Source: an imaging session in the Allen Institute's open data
# A looped film sets off volleys in the somatostatin cells of a mouse's visual cortex

For 76 minutes a mouse watched natural films. During 55 of them, each shown once, the somatostatin (Sst) interneurons of its primary visual cortex were mostly quiet unless it ran, and only occasionally fired together. During one other film, shown 20 times in the middle of the session, they fired in frequent volleys that took in up to half of the active population at once. When that film ended, they went quiet again.

Sst cells can come to favour familiar stimuli, so this looks at first like memory forming. The timing argues otherwise, because full-sized volleys came on the very first viewing. What the session shows is an inhibitory network that particular scenes call up in overlapping groups, more readily in its deeper cells than in its shallow ones.

## The circuit and the experiment

Other work has established the outline of this circuit. Most Sst cells in the upper cortex inhibit the dendrites of pyramidal neurons, and they also inhibit other interneurons. Each excitatory synapse they receive is weak, so it takes strong or coordinated input to make them fire (reviewed by Montgomery and colleagues, 2022), but these synapses strengthen rapidly during repeated firing (see Hayut and colleagues, 2011). The cells prefer large stimuli (Adesnik and colleagues, 2012) and high contrast, and they trade inhibition with VIP interneurons, which prefer low contrast (Millman and colleagues, 2020). An Sst cell is therefore usually pictured as a brake, applied when much of the surrounding cortex is driven together.

The mouse here was a female, 106 days old, whose Sst cells made the calcium indicator GCaMP6f. She watched passively, with no task. She was head-fixed on a disc and ran for 15% of the time. A two-photon microscope followed eight planes, each 400 µm wide, about 9.5 times a second. Their listed depths, 50 to 280 µm, may all be somewhat too shallow, since Sst cell bodies are unusual at 50 µm. The single-showing films filled the first 26 and the last 24 minutes. Between them an 81-second film looped for 27 minutes.

Counting cells seen in two planes only once, there were 170 cell bodies. Of these, 95 had clear calcium signals and are the subject of what follows. The rest were silent or too faint to judge. A cell is called active when its signal, averaged over half a second, stands above its baseline by more than twice the recording noise. A volley is a moment when at least a quarter of the 95 are active together.

The pictures in the films were not available. However, a little light from the screen leaked into the microscope. It was removed from the cells' signals, and it supplies a rough record of screen brightness.

## 1. Sst activity roughly doubles during the repeated film

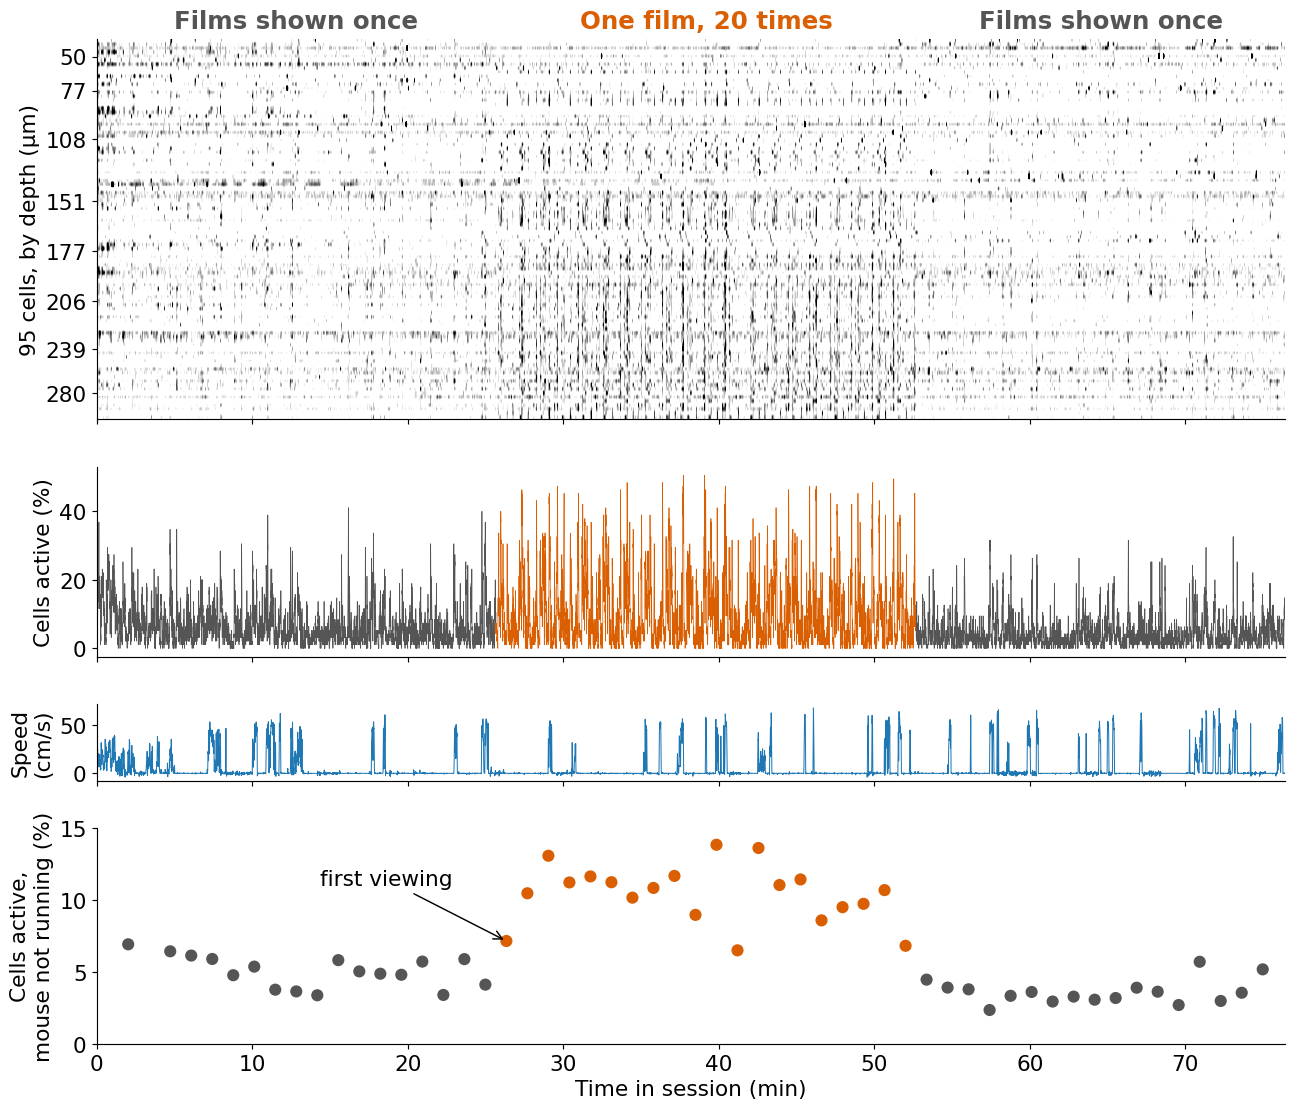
With the mouse not running, 5.0% of the cells were active at an average moment before the repeated film, 10% during it and 3.6% afterwards. That is 2.4 times the overall level for the single-showing films; inferred spikes gave a ratio of 1.9 and the average calcium signal 1.6. The contrast was sharper for collective events. At rest, volleys came 3.8 times a minute in the repeated film and 0.3 times a minute in the others. Moments with a third of the cells active, running included, occurred 55 times in the 27 minutes of the loop and 8 times in the other 49 minutes.

The change was widespread. Fifty-four cells were at least twice as active in the loop as they were both before and after it, and only seven were less than half as active. An ordinary 81-second stretch of the other films typically doubled the activity of about a dozen cells, and at most about 30. Single viewings of the repeated film doubled that of about 35 to 60.

Slow fading of the signal cannot produce a rise followed by a fall. The mouse ran less during the loop than outside it, and the screen was about as bright on average. The ratio was also 2.4 when all 170 cell bodies were counted, and 2.2 for cells chosen by their signals in the other films alone.

The probable mechanism lies in the synapses that excite these cells. If an Sst cell needs pyramidal neurons to fire together or in bursts, most natural footage may leave it just short, and a modest increase in such drive would bring in many cells at once. Strong dendritic inhibition from this source would then be an occasional event in natural vision, with a frequency that depends heavily on what is being watched.

## 2. Volleys are there from the first viewing and do not keep growing

In other experiments, Sst responses grow as a stimulus becomes familiar over days (Makino and Komiyama, 2015; Hayden and colleagues, 2021; both reviewed by Montgomery and colleagues). These cells showed no sustained growth over minutes.

On the first viewing, two of the film's three main volleys already had their usual size, and the third failed. Overall, 7.1% of cells were active while the mouse was not running. That was just above the best of 34 equally long stretches of the other films, although by inferred spikes several of those stretches ranked higher. Compared at the same moments of the film, the first viewing reached 83% of the average later level, and about three-quarters of the level in viewings 2–6. Even leaving out its last 11 seconds, with the failed volley, it was about 15% below those five viewings. A modest step up after one exposure is therefore possible.

From then on activity eased downward. It fell by 9 to 20%, depending on the measure, between viewings 2–6 and viewings 16–20, and the fall was not significant by every measure. The pattern across cells barely moved: neighbouring viewings correlated at 0.54, and viewings ten apart at 0.50. Of the 71 most reliable cells, only about nine changed steadily, most of them downward. One tripled its response and two lost about half of theirs.

The simplest reading is that something in this film suits inputs the cells already had. One alternative stays open. The session's records do not say whether the mouse had seen the film on an earlier day, and a memory formed then would also be present from the first viewing. With only one repeated film, content and older familiarity cannot be separated.

## 3. The preference is stronger in deeper cells

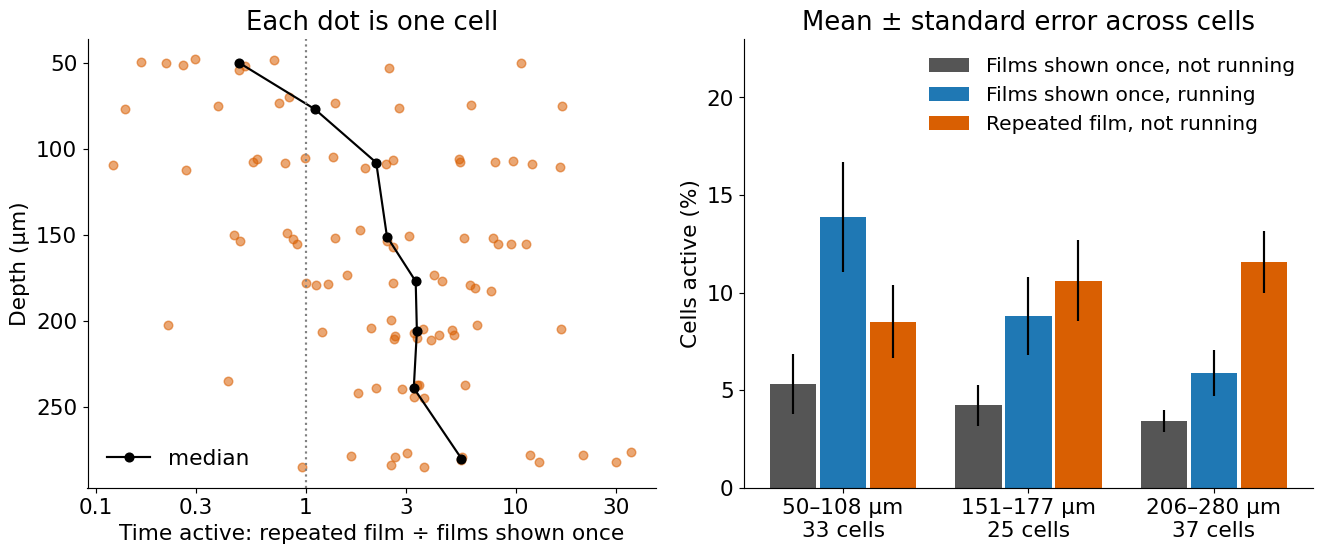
The median cell in the shallowest plane, one of only nine, was half as active in the repeated film as in the others. The ratio rose to 1.1 at 77 µm and passed 2 at 108 µm, then levelled off a little above 3 from 177 to 239 µm (rank correlation with depth across cells 0.38, p < 0.001). The median of 5.5 at 280 µm is uncertain, because cells there ranged from about 1 to over 30. Below 200 µm, 29 of 37 cells at least doubled their activity. In the top three planes 13 of 33 did, and the cells there scattered widely in both directions. The gradient held against the earlier films and the later films separately, but it was weaker and not significant among the 55 cells with the cleanest signals (0.21).

Shallow cells made more of running. During the single-showing films, running took the top three planes from 5.3% to 13.9% active, and the bottom three from 3.4% to 5.9%. For 34 of the 37 deep cells, the repeated film with the mouse at rest drove at least as much activity as running did during the other films. That was true of only 13 of the 33 shallow cells. The running gradient is the less secure of the two, since the proportional effect of running on individual cells did not vary with depth.

Cortical interneurons come in molecular subtypes that differ in how they follow brain state (Bugeon and colleagues, 2022). One guess is that the mix of Sst subtypes changes across these 230 µm. Another is that deeper cells lie closer to the visual drive ascending from layer 4, while shallow ones receive more input related to state. No subtype was identified here.

## 4. A few scenes trigger volleys, and brightness alone does not

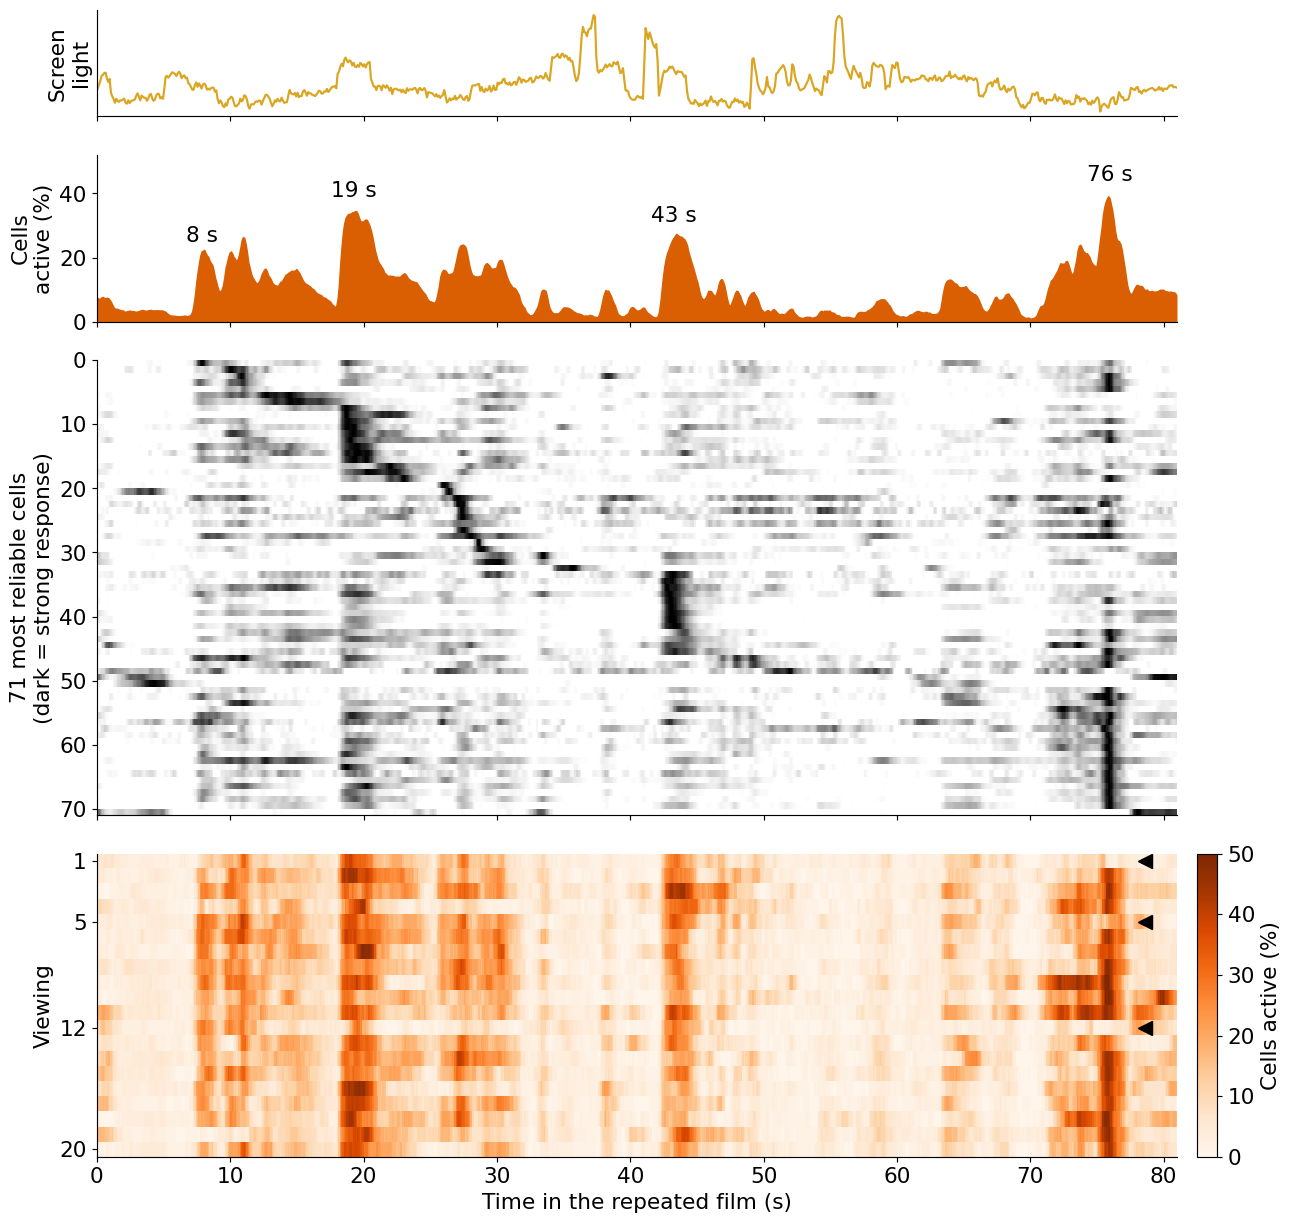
Of the 95 cells, 94 followed the repeated film more consistently than chance. The median cell's response correlated at 0.44 between two single viewings. The cells were also selective: a typical reliable cell spent only 4 of the 81 seconds above half of its peak response.

Their preferences piled up on the same few moments. The three largest volleys came about 19, 43 and 76 seconds into the film, and at their peaks typically involved 39%, 31% and 45% of the cells. These three moments last about six seconds in total, yet 42 of the 71 most reliable cells gave their largest response in one of them. Timing was tight. The volley at 19 seconds reached half height 0.27 seconds after an abrupt brightening of the screen, a delay that includes the indicator's own rise. On the middle half of the viewings that delay fell within a span of 80 milliseconds.

The volley at 43 seconds also began with a brightening, yet light alone did not recruit the cells. The three brightest moments of the film left only 2 to 3% of them active, and the largest volley came while the screen was comparatively dark. Across 185 abrupt brightness steps in the other films, many of them presumably scene cuts, 4.4% of cells were active just before and 4.3% just after.

These cells therefore seem to respond to something in the structure of a scene. Given their known tuning, large areas of high-contrast pattern or coherent motion are good candidates, but without the pictures that is a guess.

## 5. A volley can fail as a unit

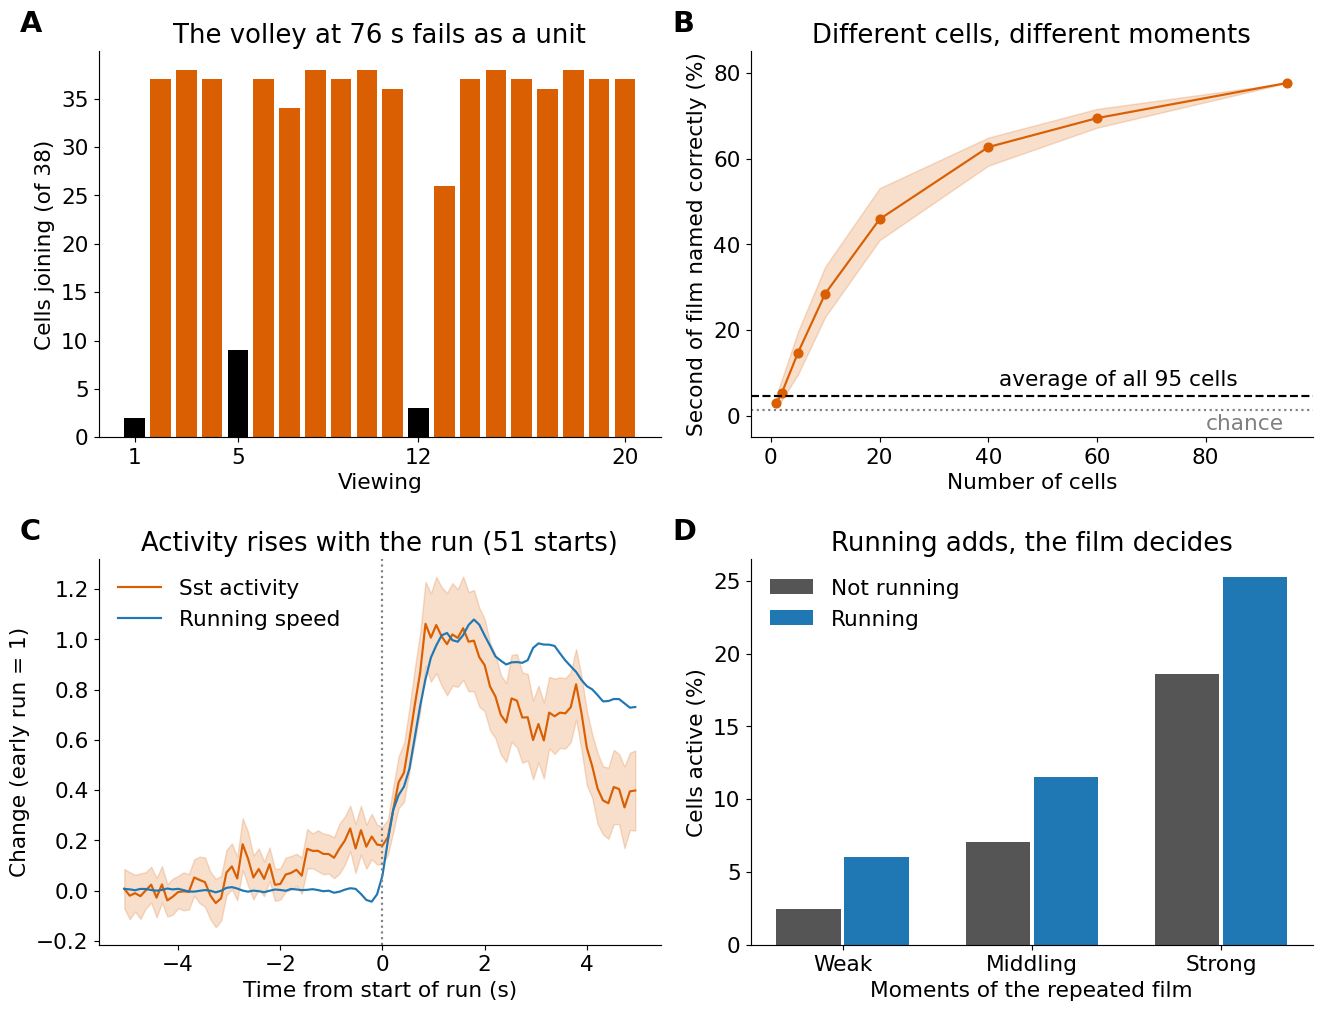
The volley at 76 seconds had 38 regular members, spread over all eight planes and the full width of the field. On 16 viewings, 34 to 38 of them joined in, meaning that they reached at least half their usual response. On one viewing 26 did. On the first, fifth and twelfth viewings, only 2, 9 and 3 did (panel A). Had the cells failed independently at the same rates, the worst viewing would still have included about 27.

At those three moments the mouse was still, the film was playing normally, and steadily glowing cells nearby stayed in focus. Other volleys could fail too. A smaller one at 8 seconds vanished on the nineteenth viewing, and the one at 19 seconds lost over half its members on the twelfth. The one at 43 seconds never failed, always bringing in at least two-thirds of its members.

Fatigue does not explain the failures. More activity in the preceding five seconds went with a larger volley at 76 seconds (rank correlation 0.57), and the other three volleys leaned weakly the same way (0.2 to 0.3). No volley's size depended significantly on its size in the previous viewing. The population's departures from its usual response were mostly brief, keeping a correlation of about 0.5 after one second and 0.1 after five. The twelfth viewing was an exception: the mouse fidgeted through nearly half of it, and activity over the whole viewing was under two-thirds of normal.

The members evidently share an input, or a gate, that can drop out for seconds. It could be cortical, such as a pyramidal assembly that fails to ignite or a burst of inhibition from VIP cells. It could equally be a change in arousal, or the eye, since a shift of gaze or a lowered lid would remove the trigger from all the cells together. No eye measurements were available to decide.

## 6. Scenes call up overlapping but recognisable groups

The pattern of cells in each of those four volleys repeated almost exactly between two halves of the viewings, with correlations of 0.95 or more. The volleys at 8, 19 and 76 seconds drew on a common core, and their patterns correlated with one another at about 0.7. Nearly two-thirds of the cells in the volley at 19 seconds also joined the one at 76. The volley at 43 seconds stood apart, correlating with the others at only 0.2 to 0.3. Over the whole film, the strongest common time course accounted for a third of the repeatable response, and about ten independent ones were needed for 80%.

The differences are enough for the identity of the active cells to tell which part of the film is playing (panel B). On a viewing held out from training, the 95 cells identified the correct second out of 81 on 78% of occasions, against a chance level of 1.2%. Five randomly chosen cells managed 15%, ten 29%, twenty 46% and forty 63%. The average of all 95 managed just 5%, and the leaked screen light alone 8%. Even in the quieter half of the film the cells scored 74%, so the information is not confined to volleys.

The common core lay mostly deep. Below 200 µm, the film responses of two cells correlated at 0.37 on average, even when they were in different planes. Shallower cells were far more individual, at about 0.1. Sideways distance mattered less: cells under 50 µm apart across the cortex correlated at 0.24, and cells over 300 µm apart at 0.15. Pairs that shared preferences in the repeated film also tended to be active together during the other films (correlation across pairs 0.58).

The groupings therefore outlast any one film. One guess is that the deep cells share much of their excitatory input, while each shallow cell draws on its own subset of excitatory neurons. Whether this specificity reaches their targets is unknown. If each pyramidal dendrite pools many Sst cells, it would receive something close to the average, and most of the detail would be lost.

## 7. Running raises activity as the run begins

Running increased Sst activity in both kinds of film. At matched moments of the repeated film, 13.1% of cells were active during running and 8.4% otherwise. The film still set the pattern (panel D): weak moments went from 2.5% to 6.0%, and strong ones from 19% to 25%. During the single-showing films, 38 cells were significantly raised by running. Between 5 and 24 were lowered, depending on the measure.

The cells gave little warning of a run (panel C). Across 51 starts, their activity reached half its rise 0.5 seconds after the disc began to turn, and speed did so at 0.6 seconds. About a fifth of the rise was present in the last second before the start. That early part was statistically marginal, and the mouse was already shifting on the disc. When a run ended, activity dipped slightly below its resting level for a few seconds.

Ten cells distinguished running from rest with 70% accuracy, and all 95 with 88%, against a chance level of 50%. Some of this is probably movement of the brain, because the 75 faint or silent cell bodies scored 76%. The decreases in particular deserve caution, as many of those faint cells dimmed too. The increases look real: of 14 running-excited cells that were visible in two planes, 13 brightened in both, whereas a shift of focus should brighten one view and dim the other.

A simple disinhibition model, in which running excites VIP cells and they silence Sst cells, predicts the opposite of what most of the affected cells did. The result agrees instead with Pakan and colleagues (2016), who found that running raises Sst activity during visual stimulation and has little effect in darkness. Probably running strengthens the excitation reaching Sst cells by more than it strengthens their inhibition.

## What to take from one session

In this mouse, Sst activity during natural vision was sparse, precisely timed and specific to the scene. The switch to the looped film changed it about as much as running did, and more than the repetitions that followed. All of this rests on one patch of cortex and one repeated film. Calcium signals miss weak firing, so a quiet cell need not be a silent one, and this mouse line also labels a small minority of fast-spiking interneurons (Hu and colleagues, 2013). The deciding experiment would loop several films, some known to be new to the animal, while tracking its eye. If content is the cause, the same scenes should set off volleys at first sight in other mice.

